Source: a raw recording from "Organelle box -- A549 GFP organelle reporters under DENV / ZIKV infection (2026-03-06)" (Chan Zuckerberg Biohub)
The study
Live A549 human lung adenocarcinoma cells, each well carrying one GFP-tagged organelle marker, were imaged in 3D every 6 h under dengue virus, Zika virus or no infection (two uninfected wells). For this marker there are 9 dengue fields (well C2), 9 Zika fields (D2) and 16 uninfected fields (A2, B2).

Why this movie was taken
It is one dengue field from well C2, part of a systematic collection for comparing organelles across conditions; it was not chosen for what it shows and may be uneventful. Left: GFP-tagged TOMM70, a marker of the mitochondrial outer membrane, as a spinning-disk maximum projection that may not span the whole cell depth (gamma 0.7, fixed contrast; brightest parts can saturate). Right: the same field in label-free phase, reconstructed from brightfield, one plane. 0.353 µm per pixel. Only 4 frames, at 0, 6, 12 and 18 h after the first; filming began a few hours after virus was added (exact delay and dose not given). No channel reports which cells are infected. Cells can move, divide or detach unseen between frames. Bleaching, drift and focus are uncorrected.

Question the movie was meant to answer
Do the mitochondrial network, cell shape or cell number change over 18 h in a dengue-exposed well, and if so how?

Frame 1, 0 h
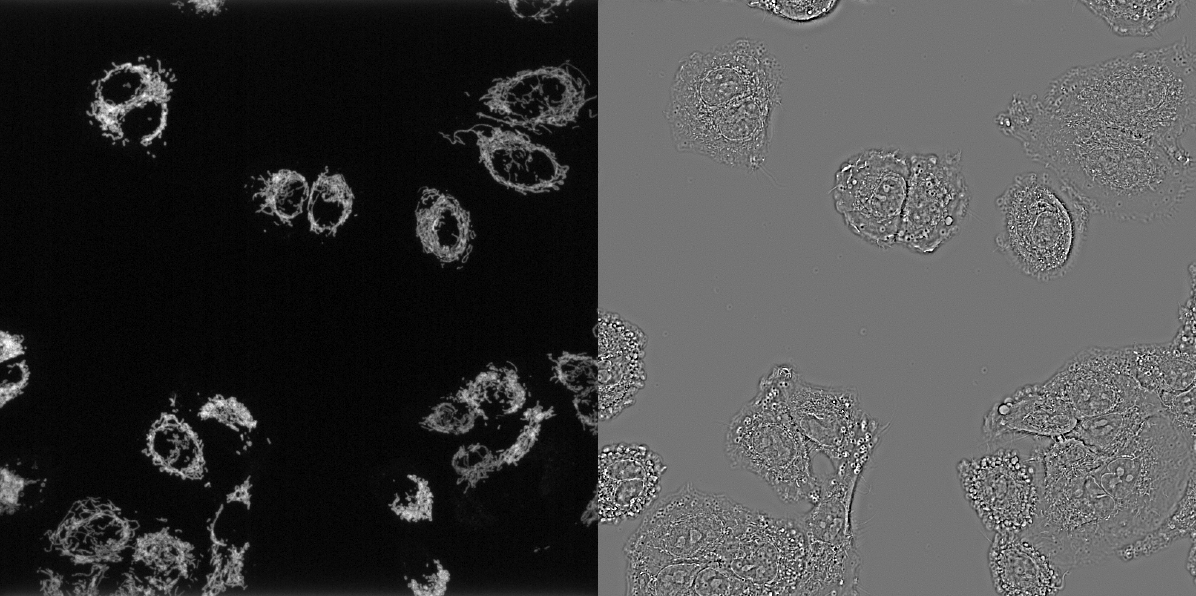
These A549 lung epithelial cells carry GFP on TOMM70, an outer-membrane receptor that helps chaperone-bound precursor proteins enter mitochondria. The signal therefore outlines the organelle's shape but does not report its respiration or membrane potential. Mitochondria normally travel along microtubules while fusion and fission balance their length.

Dengue virus replicates on remodelled ER membranes, which contact mitochondria. In other work, infection has been reported both to elongate mitochondria, by lowering DRP1 activation [PMC12469820], and to impair their fusion through mitofusin cleavage, including in A549 cells [PMC4696832]. The experiment asks whether either shift, or cell loss, appears here.

At this first time point, a few hours after virus addition, most labelled cells keep threadlike, partly interwoven mitochondria caging dark nuclei, while phase shows the cytoplasm spreading well beyond them. A few cells gather theirs into a dense cap beside the nucleus, and some have shorter pieces at the edge, so variation already exists. In the lower-right island a large flat area holding two overlapping nuclei has only a trace of TOMM70 signal around them, although neighbours in the same sheet are bright, so its cell or cells probably express little reporter.

The cells are attached in loose islands or pairs, some flat and others compact and granular, with no widespread rounding or blebbing. Nothing identifies which are infected, so this is a baseline.

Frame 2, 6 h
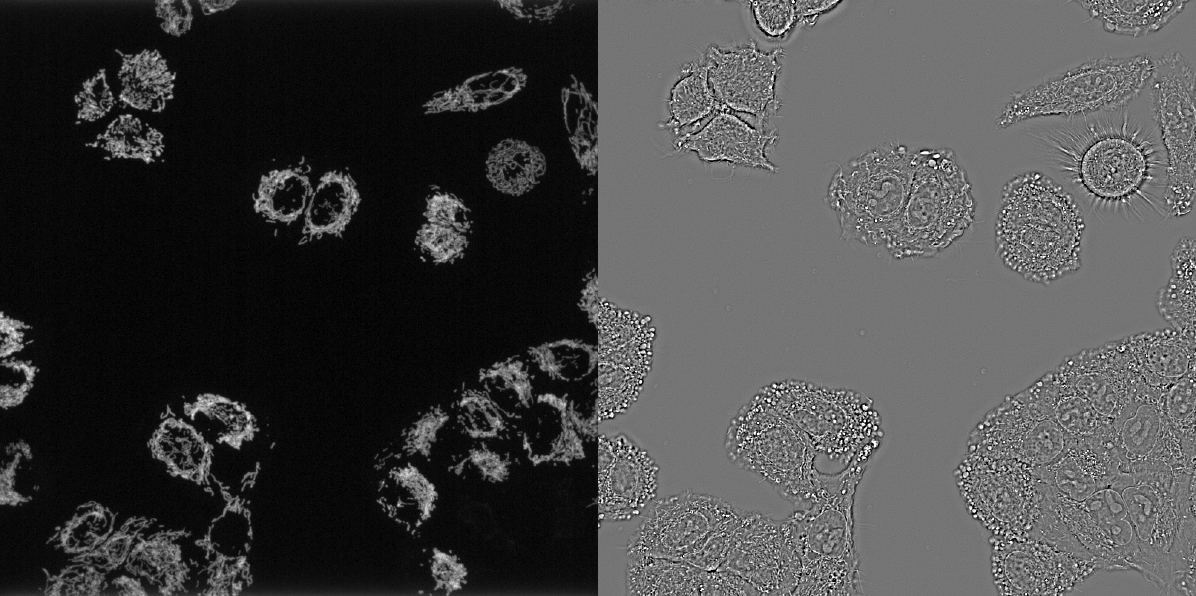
The population is still proliferating and spreading, with no clear sign of dengue-driven damage. In the upper-right group, where two flat cells sat before, a spindle-shaped cell now lies beside a sphere with radiating retraction fibres. That sphere is probably a cell rounding up for mitosis: it has pulled in its body but stays tethered to old adhesions, without blebs. Its mitochondria are spread through the cytoplasm, many still curved threads, so any mitotic fission (in other cells, CDK1 activates DRP1 [PMC8595210]) looks incomplete.

The upper-left pair has become three compact cells with sharp borders, most simply through an unseen division. Their mitochondria have left the bright clumps around the nuclei and are dispersed through each cell as short rods and threads, which may reflect compaction or recent mitosis rather than new fission. The isolated oval cell, which had one nucleus, now holds two mitochondrial masses separated by a narrow cleft. A nucleus is outlined in phase beneath the cleft but the upper one is hard to see, so nuclear division is likely though not certain. Its edge has become strongly beaded, as has that of the lower-central pair.

The lower-right island has closed into a smooth-edged sheet. Other cells, including the central pair, keep threadlike perinuclear networks, so there is no uniform shift toward fusion or fission.

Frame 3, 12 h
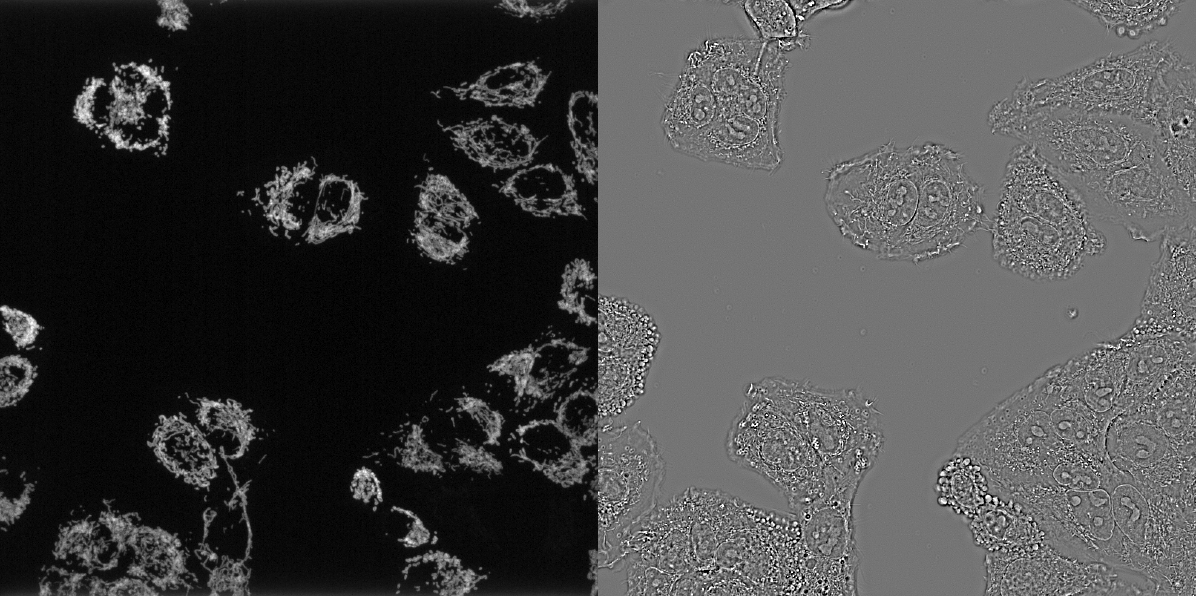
The rounded upper-right cell has most likely completed mitosis. In its place lie two flat cells, each with its own nucleus and a threadlike TOMM70 network, beside the persisting spindle-shaped cell. Their mitochondria have been shared out and spread again along with the cytoplasm.

The compact upper-left trio has flattened into one patch without clear borders, so the earlier compaction was reversible. It contains at least three nuclei and probably four, so a further division may have occurred or one compact cell may already have held two. Close adhesion can hide borders, and fusion is unproven. Their mitochondria are dense near the nuclei, with separate short rods at the edges. The isolated oval cell now has two distinct nuclei, so its nucleus has divided since the start, although threads between its two masses and one shared outline leave completed cytokinesis uncertain.

At the lower-right island's edge, one granular cell with a single nucleus has given way to two smaller beaded cells, each with a nucleus and condensed TOMM70 signal, most likely daughters. The parent was already beaded, so their granular look need not be new stress. The lower-central pair has lost most of its beading and spread a thin margin, and at the left edge a flat cell lies where a beaded one stood. The left cell of the central pair has thicker, clumped mitochondria, while its neighbour keeps long threads. Changes remain cell-specific and cannot be assigned to dengue.

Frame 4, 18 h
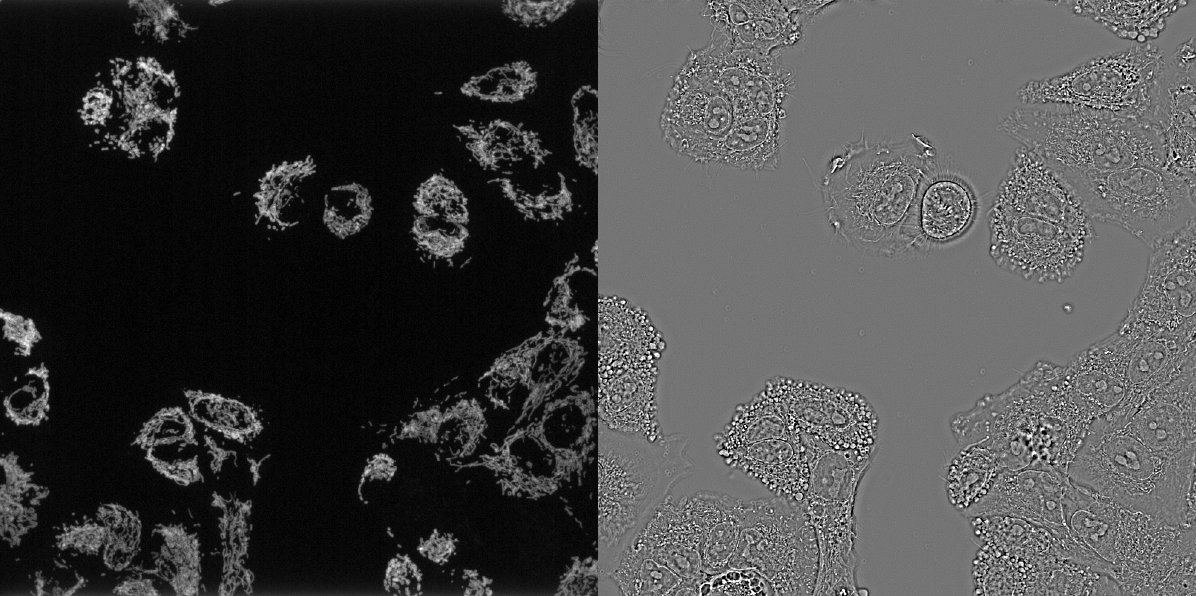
Cells are still dividing. In the lower-central pair, the left cell now holds two nuclei divided by a band of mitochondria where it had one, so its nucleus has divided since the last frame; a border between them is not certain. The pair is strongly beaded again. The isolated oval cell was already beaded and stays so, its two nuclei and two mitochondrial masses now more distinct. The upper-right spindle cell has become more compact and granular. Stress, infection or ordinary retraction could cause this texture.

In the central pair, the right cell has rounded up beside its still-flat neighbour. Its smooth outline, fine retraction fibres and lack of blebs suggest mitotic entry, and a bright band near its middle might be aligned chromosomes. Its mitochondria form a shell of crowded, curved threads around a dark interior.

The upper-left patch remains spread, but one cell's mitochondria have gathered into a compact ball beside its nucleus, about 11 µm across. At the lower-right edge both small granular cells probably persist, each with a nucleus and condensed mitochondria. Nearby, a cluster of dark vesicles about 15 µm wide has appeared beside a nucleus, perhaps vacuoles or engulfed debris. In the lower-left island, a round body at least 20 µm wide with a vacuole-filled rim and TOMM70 signal has also appeared at the field edge; it may be a vacuolated or engulfed cell.

Spread cells in the lower-right island keep long, partly bundled threads. Over 18 h, mitochondrial form stays cell-specific, without a field-wide shift or obvious cell loss.

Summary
TOMM70 helps precursor proteins enter mitochondria; here its GFP tag outlines the organelle as A549 cells spread, contract and divide. At 0 h most labelled cells keep threadlike networks around their nuclei, while a few hold dense caps or short pieces. By 6 h the upper-left pair has become three compact cells, the one-nucleus oval cell holds two mitochondrial masses, and an upper-right cell has rounded up, held by retraction fibres, with its mitochondria dispersed. By 12 h two flat cells with threadlike networks lie in its place, most likely its daughters, so the organelles were shared and spread again. The upper-left cells have reflattened with three or four nuclei, the oval cell has two nuclei, and a granular cell at the lower-right island's edge has become two. At 18 h the left cell of the lower-central pair has two nuclei and one of the central pair is rounded, probably for mitosis. The lower-central pair is beaded at 6 h, flatter at 12 h and beaded again at 18 h, so there this state is reversible. Where mitochondria lie follows each cell's shape, but their length does not simply do so: the upper-left cells have short rods even when flat.

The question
Partly. Cells cover more of the field, about 46% at 0 h and 56% at 18 h, and nuclei are added in several places: upper left, oval cell, upper right, lower-right edge and lower-central pair. Cells also cross the field edge, so an exact count is not possible, but no loss is evident; both small granular cells seen at the lower-right edge at 12 h probably persist. The mitochondrial network changes in individual cells without uniform elongation or fragmentation: the mean unbranched segment stays at 1.8 to 1.9 µm at all four times, although the same measure separates cells with long threads (about 2.2 µm) from those with short rods (about 1.5 µm). Two fields from one uninfected well give a similar, steady range (1.7 to 1.8 µm), also gain cover, and also contain beaded and rounded cells, so none of these features is specific to dengue. Infection is unmarked and two control fields from one well are few, so an effect confined to some cells cannot be excluded.

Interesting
1. Beaded, granular margins come and go (lower-central pair: 6 h, less at 12 h, again at 18 h), and a beaded cell at the left edge is probably the flat one there from 12 h. This suggests reversible contraction rather than steady damage. Uninfected cells show it too. I am fairly sure of the pattern, not its cause. Imaging every 5 to 10 min with a membrane dye and a viral-protein stain at the end would test it.

2. Nuclei share outlines without clear borders: two in the oval cell, two in the left cell of the lower-central pair at 18 h, and three or four in the upper-left patch, whose borders were sharp at 6 h. Recent division with tight adhesion is likeliest; failed cytokinesis or fusion is possible. Membrane and nuclear labels, or dye transfer between cells, would decide.

3. Two vacuolated structures appear at 18 h: a cluster of dark vesicles in the lower-right island and a round, vacuole-rimmed body in the lower-left island, cut by the field edge. They may be swollen compartments or engulfed cells. This is a guess. LAMP1, a pH-sensitive dye and a caspase reporter, imaged frequently and compared with uninfected wells, could separate these.

